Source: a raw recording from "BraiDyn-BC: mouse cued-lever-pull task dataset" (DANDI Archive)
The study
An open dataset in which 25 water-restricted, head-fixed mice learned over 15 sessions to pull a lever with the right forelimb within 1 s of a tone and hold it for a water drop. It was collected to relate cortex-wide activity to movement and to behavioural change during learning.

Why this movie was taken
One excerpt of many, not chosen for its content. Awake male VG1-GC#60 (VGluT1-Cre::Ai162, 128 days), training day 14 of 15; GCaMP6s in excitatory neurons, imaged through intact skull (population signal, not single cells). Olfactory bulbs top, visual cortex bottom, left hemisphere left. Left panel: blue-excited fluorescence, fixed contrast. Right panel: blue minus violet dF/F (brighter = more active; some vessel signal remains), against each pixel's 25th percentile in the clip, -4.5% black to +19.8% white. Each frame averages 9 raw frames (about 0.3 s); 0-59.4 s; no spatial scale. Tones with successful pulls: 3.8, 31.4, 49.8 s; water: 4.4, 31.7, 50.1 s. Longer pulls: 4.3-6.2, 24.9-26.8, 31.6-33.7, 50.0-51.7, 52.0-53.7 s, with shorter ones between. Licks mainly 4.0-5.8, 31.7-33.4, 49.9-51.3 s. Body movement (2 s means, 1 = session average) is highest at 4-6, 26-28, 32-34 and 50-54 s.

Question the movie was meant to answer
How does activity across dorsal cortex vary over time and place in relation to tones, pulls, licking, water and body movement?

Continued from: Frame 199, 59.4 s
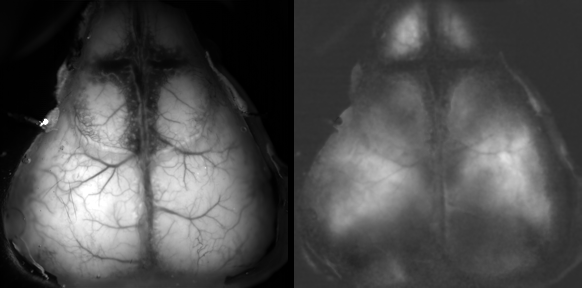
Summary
Excitatory neurons across dorsal cortex pass through brief, mostly bilateral states, set by motor commands, body feedback, thalamic input and probably arousal, which GCaMP6s reports as slow population calcium. Cued pulls near 3.8, 31.4 and 49.8 s recruit limb, orofacial and frontal motor cortex within about a second, but from different starting patterns. The uncued pull at 24.9 s raises nearly all cortex and then both limb areas, to nearly equal peaks at 26.1 s. A clear bias opposite the pulling forelimb appears only late in the 52.0-53.7 s pull, when the right forelimb area fades and the left persists. After longer pulls or pull series, frontal cortex fades first while posterior somatosensory cortex and olfactory bulbs stay active (8.1, 27.6, 35.1, 54.9 s), probably with whisking and sniffing. Somatosensory activity without tone or water (10.2-12.9, 37.5-40.5, 43.2-45.6, 57.6-59.4 s) accompanies shorter recorded pulls. Between pulls, limb and trunk cortex drops below baseline at 20.4, 23.7-24.6 and 47.4-48.6 s, while midline, frontal or visual areas stay raised, and visual cortex fires sudden bursts of its own (0.3, 24.6, 48.6 s).

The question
This movie answers it partly. Movement is the clearest correlate: limb-cortex activity follows lever pulls with a lag of about 0.6 s (correlation 0.79) and tracks body movement (0.81 over 2 s bins), and it rises with pulls whether cued (4.2-6.0, 31.8-33.9, 50.1-51.6 s) or not (10.2-11.4, 25.2-26.7, 39.0-40.2, 52.0-53.7 s). Tone and water are unnecessary, and so, for most uncued pulls, is licking. Tone effects remain unresolved, because activity was already changing before each tone and pulls followed at once. Licking overlaps pulling, and no separate water response emerges. Movement does not explain everything: limb cortex can begin rising 0.2-0.3 s or more before the lever moves, visual bursts occur while limb cortex is silenced, and the bulbs follow their own time course. Three rewarded trials from one late session cannot show learning or causation, and blood signal inflates some widespread rises.

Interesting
1. The olfactory bulbs stay near baseline during the main lick bouts and rise as they end in all three rewarded trials (6.0, 33.6, 51.6 s), and again after uncued licks at 10.5-10.9 s. During uncued pulls without licking they can rise during the pull itself. The next day's session of the same mouse shows the rise most clearly after three lick bouts, and in its lick-free rest session the bulbs are high during pulls; another mouse shows no clear pattern. Licking may restrain sniffing, or the mouse may resume odour sampling; confidence is moderate for the timing, low for the cause. Record nasal airflow and vary lick duration.

2. Limb cortex falls below baseline while anterolateral frontal cortex rises (1.2, 23.7-24.6, 46.8-47.7 s), and visual cortex can then jump to about 13% within 0.3 s (24.6 s). The same combination occurs in this mouse's rest session, without tones or rewards, so it is an internal state rather than task preparation. Less thalamic drive or more local inhibition could silence limb cortex, and eye movements or arousal shifts could drive the visual bursts. Confidence is good for the pattern, low for the mechanism. Film the eye and pupil, and record thalamus and interneurons.

3. Hemispheric balance varies from pull to pull. Cued pulls and the 52.0-53.7 s pull favour left limb cortex, several shorter uncued pulls favour the right (12.2, 38.9, 43.5-45.5 s), and the pull at 57.6 s favours the left again. In the rest session 14 of 15 pulls favour the right. Bracing with the left limbs during unrewarded pulls might explain this; confidence is low. Track both forelimbs and whiskers on video, and test across sessions and mice.

